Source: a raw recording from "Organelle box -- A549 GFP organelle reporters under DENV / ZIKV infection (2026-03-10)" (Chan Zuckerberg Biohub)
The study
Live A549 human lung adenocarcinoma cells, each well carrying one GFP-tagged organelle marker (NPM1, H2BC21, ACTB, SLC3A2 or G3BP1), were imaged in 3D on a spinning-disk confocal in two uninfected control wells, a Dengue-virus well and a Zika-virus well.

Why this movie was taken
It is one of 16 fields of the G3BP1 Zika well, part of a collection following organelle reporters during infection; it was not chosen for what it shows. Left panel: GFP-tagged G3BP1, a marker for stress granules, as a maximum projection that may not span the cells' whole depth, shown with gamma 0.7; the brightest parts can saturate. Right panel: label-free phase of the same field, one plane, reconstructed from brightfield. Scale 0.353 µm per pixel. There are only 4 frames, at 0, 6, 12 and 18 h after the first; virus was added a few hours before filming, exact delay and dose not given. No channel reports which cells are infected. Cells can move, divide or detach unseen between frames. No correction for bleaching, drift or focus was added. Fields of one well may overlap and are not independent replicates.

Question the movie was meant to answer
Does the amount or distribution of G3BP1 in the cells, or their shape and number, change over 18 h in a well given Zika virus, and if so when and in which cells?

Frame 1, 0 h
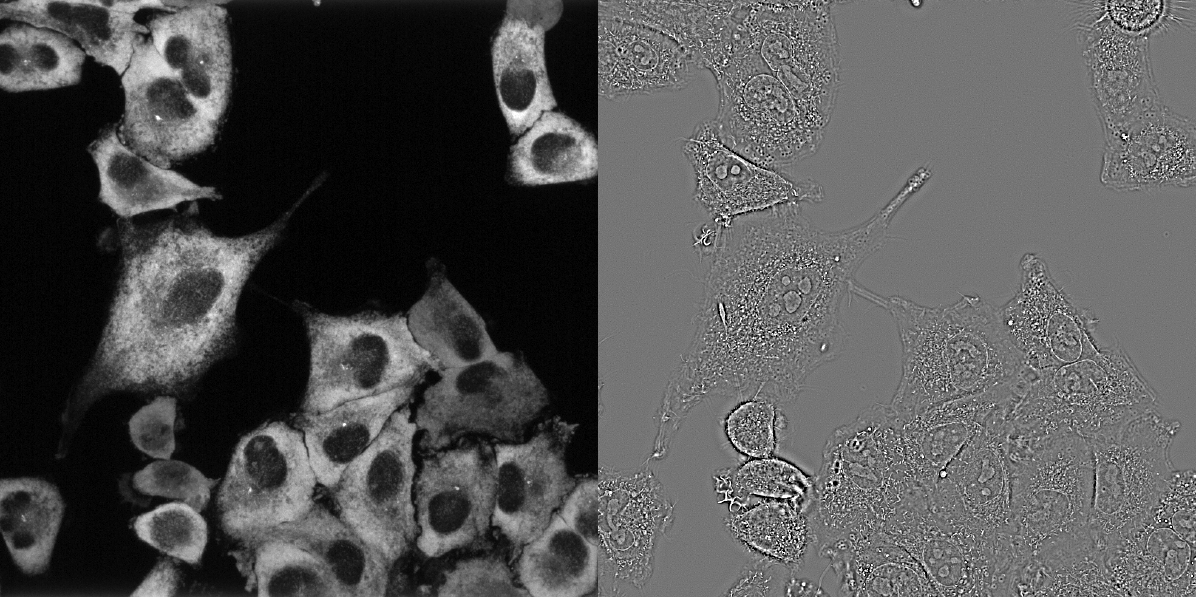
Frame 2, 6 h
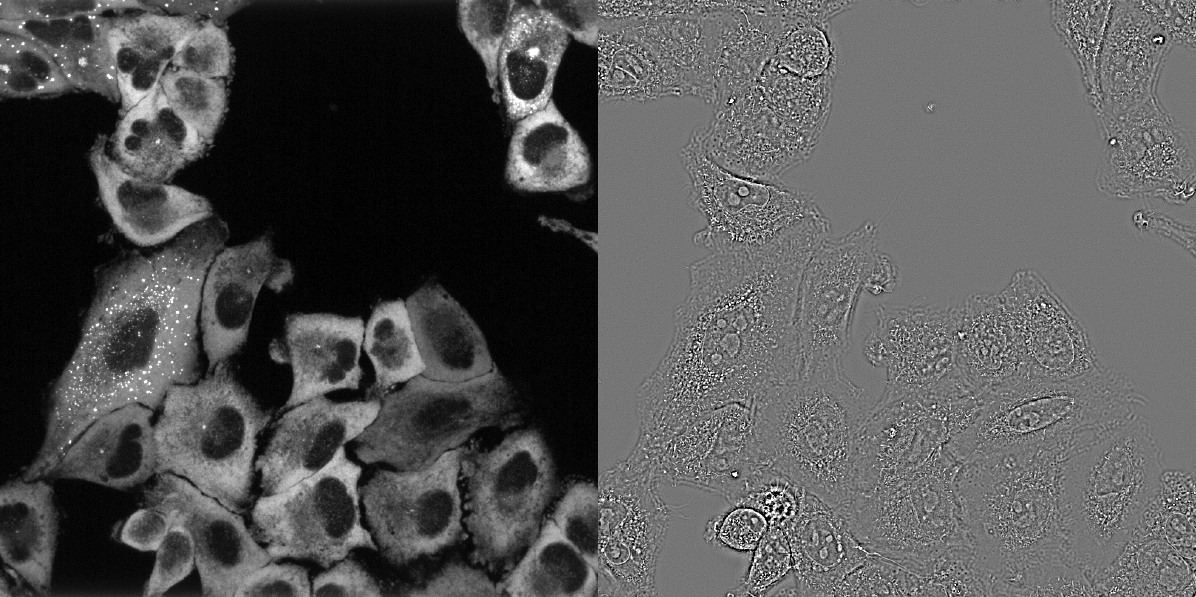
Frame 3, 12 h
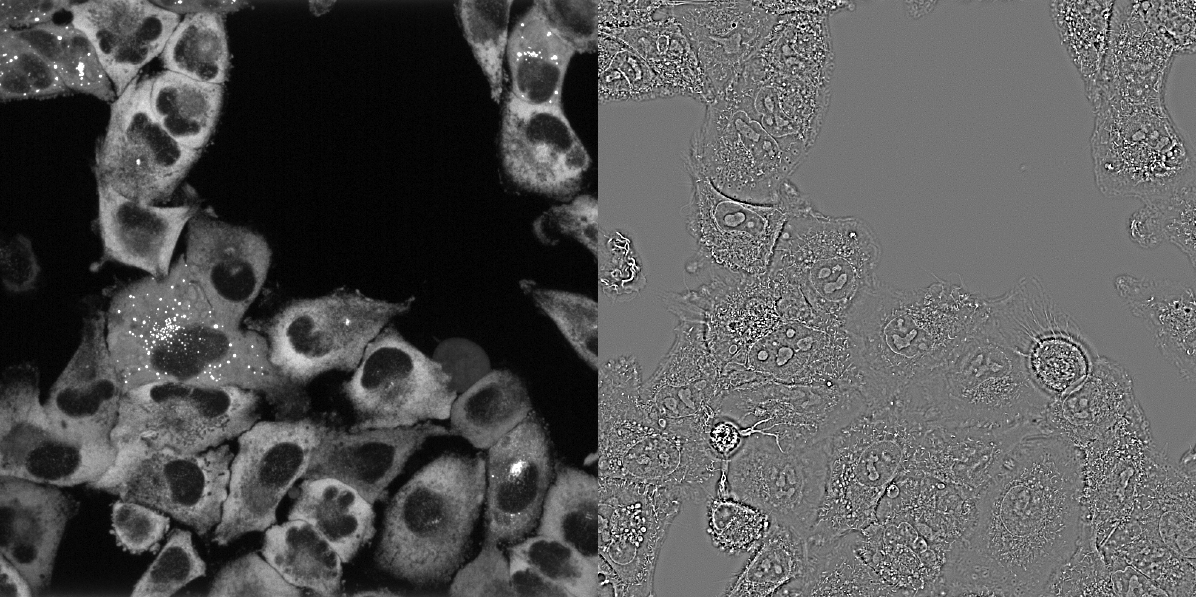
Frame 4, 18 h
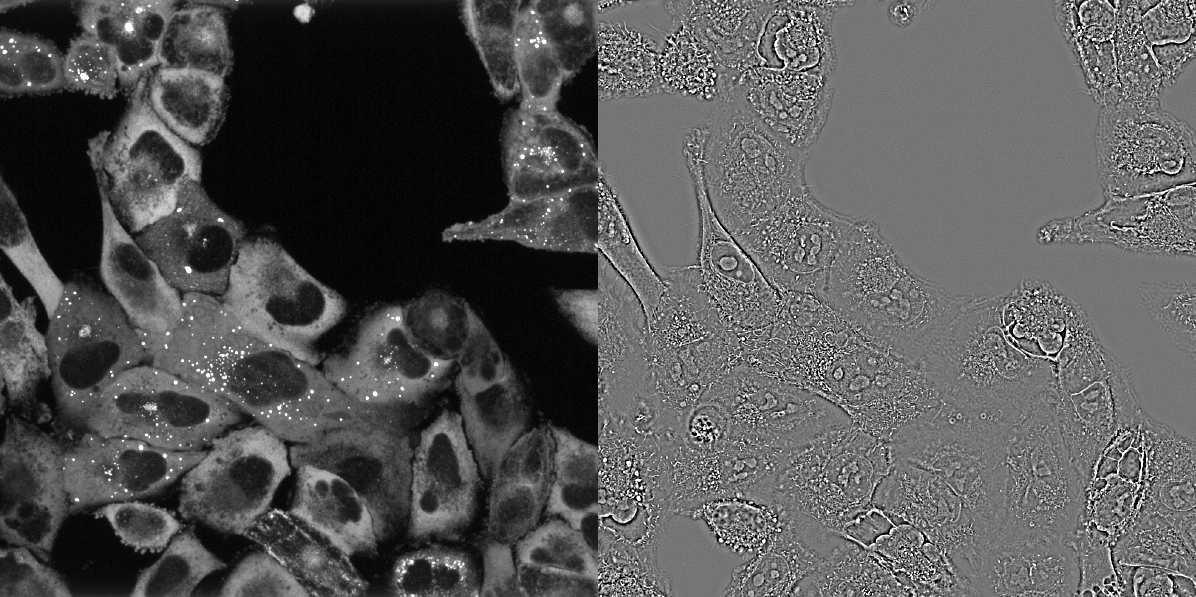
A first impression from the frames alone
At least two condensate forms coexist: many small round foci versus a few large lumps and textured patches. Seen: the large cell holds about a hundred or more small, compact foci. At 18 h the cell above it has only a few large lumps, some near its border, and the left-flank and notched cells combine sparse small foci with one textured, cluster-like patch. The upper-right cell already had a big patch at 6 h. Known from other work: G3BP1 enters both PKR-dependent stress granules and smaller, rounder RNase L-dependent bodies. Inference: the forms could be two pathways running in neighbouring cells, or stages of one. Because different forms are present at first detection in different cells, simple ageing by fusion is not obviously enough.

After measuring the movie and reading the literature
Dots and patches of G3BP1 often share cells
In a well given Zika virus, 14 of 31 cells with bright G3BP1 dots at 18 h also had a grainy G3BP1 patch beside the nucleus, so the two shapes often share a cell, but whether they are different structures or stages of one is untested.

The pathway idea cannot be tested in this archive: there is no stain, virus marker, knockout or fast imaging. What can be tested is whether the shapes exist and whether they divide between cells.

They exist. G3BP1 is normally spread through the cytoplasm. In this field a strict spot detector rises from 13 at 0 h to 163, 126 and 267, against 3-17 in two uninfected fields. The large cell carries 116, 72 and 73 bright foci at 6, 12 and 18 h; its outlined area also falls, so density changes little. Other cells have a grainy patch beside the nucleus of about 5-20 um2, five of seven largely unsaturated.

They do not divide cleanly. Itemised by eye in three Zika fields at 18 h, 14 of 31 foci-bearing cells also have a clear patch, 6 are ambiguous and 11 have none. The cell described as having only a few lumps also has a patch and faint fine foci. In the one Dengue field the result goes the other way: about 2 of 11 cells have both, 5 have mainly a patch and 4 mainly foci. The counts are unblinded, from one well per virus.

Published work helps only partly. Wild-type A549 cells are reported to form RNase L bodies after dsRNA, generally to the exclusion of stress granules, yet 10% of Zika-infected A549 cells had stress granules. RNase L bodies form during flavivirus infection. G3BP1 met Zika dsRNA in Huh7 cells but was not enriched in replication organelles in A549. The patch therefore cannot be named.

Ageing is a stronger rival than the first reader allowed. In 3 of 3 Zika cells that could plausibly be followed from a 6 h patch, the patch had become a looser group of coarser foci by 12 h. Against this, a Dengue cell kept its patch through 18 h, a fourth Zika patch was absent by the next frame with uncertain identity, and signal per focus in the large cell did not rise, with saturation limiting that test.

The projection matters: granules stacked in the thick cell centre could look like one patch. It does not explain absence in the controls, but it means a compact patch and a crowd of granules cannot be told apart.

I lean towards one family of small granules at different places and stages (about 45%), then two distinct assemblies in one cell (30%), then two pathways in neighbouring cells (15%). What remains new is a live co-occurrence count. Useful next: the original 3D stacks, imaging every few minutes from onset, and dsRNA, centrosome, DCP1 and eIF4G stains in parental, RNase L- and PKR-deficient cells.

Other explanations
(1) Two lasting, spatially distinct assemblies in one cell, compact bodies plus a juxtanuclear compartment at or beside the viral factory. For: coexistence in 14 of 31 Zika cells, patch-only Dengue cells, G3BP1 with Zika dsRNA in Huh7. Against: 11 of 31 lack a patch; 3 of 3 followed Zika patches did not stay compact; G3BP1 was not enriched in replication organelles in A549; no marker. About 30%; patch specifically at replication sites about 20%.
(2) PKR stress granules in some cells and RNase L bodies in neighbours (first reader). For: 11 of 31 Zika cells have foci without a patch, and the Dengue forms mostly separate by cell; rare cells with large slabs (ZIKV_5 upper left); stress granules reported in 10% of ZIKV-infected A549. Against: 14 of 31 hold both forms, while SG and RLB assembly is reported as generally mutually exclusive and wild-type A549 form only RLBs with dsRNA. About 15%; may apply to the slab cells.
(3) Enlargement of the normal juxtanuclear speck, which is a few pixels wide in uninfected cells. Possible for the patch alone, about 10%; could combine with the above.
(4) Dying or rounded cells or saturation: may explain the bright bottom-edge cells and blur the lumps, not the five largely unsaturated patches.

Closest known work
Nearest: PMC10830107 (opened): ZIKV-infected A549, G3BP1 granules in 10% of infected cells at 24 h, viral RNA depleted from them, G3BP1 not enriched in replication organelles; also states SG/RLB differences and their mutual exclusion. Same cells and virus; fixed cells, no patch-versus-foci description in the passages read.
PMC7008361 (opened): defines small spherical RNase L bodies and shows they fuse; dsRNA-treated A549 and U-2 OS.
PMC6613768 (opened): ZIKV in Huh7, G3BP1 colocalises with dsRNA.
PMC11234502 (opened): review; RLBs sequester sfRNA in DENV, ZIKV, WNV infection.
PMC13336449 (opened): RNase L activation in a substantial fraction of ZIKV-infected A549; sfRNA in P-bodies and RLBs.
PMC13426940 (opened): adenovirus mutants give either SG-like or RLB-like granules in A549.
PMC10653888 (opened) and PMC8177694 (opened): no G3BP1 granule description found.
LEFT AS NEW: only the live 6-hourly co-occurrence count of a juxtanuclear patch with dispersed foci. Figures of these papers were not seen, so they may already show it.

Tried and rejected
Loose detectors failed to separate controls. Large-cell outlines in a check missed part of the cell; redrawn in a check, but area still changes between frames. Draft claims withdrawn on recheck: 'about 18 of 24', 'most cells', 'for hours', and two distinct assemblies at 70%. Fusion in the large cell: not supported. Phase at patch sites: a granular juxtanuclear zone, nothing unique to the patch. Artefacts: the projection can stack granules from the thick central region into an apparent patch, or place granules above the nucleus beside it, so compact patch versus crowd cannot be separated; size reduction and compression may merge fine granules; saturation hides texture in lumps. None of these explains absence in controls. Not blinded; onset not tracked.

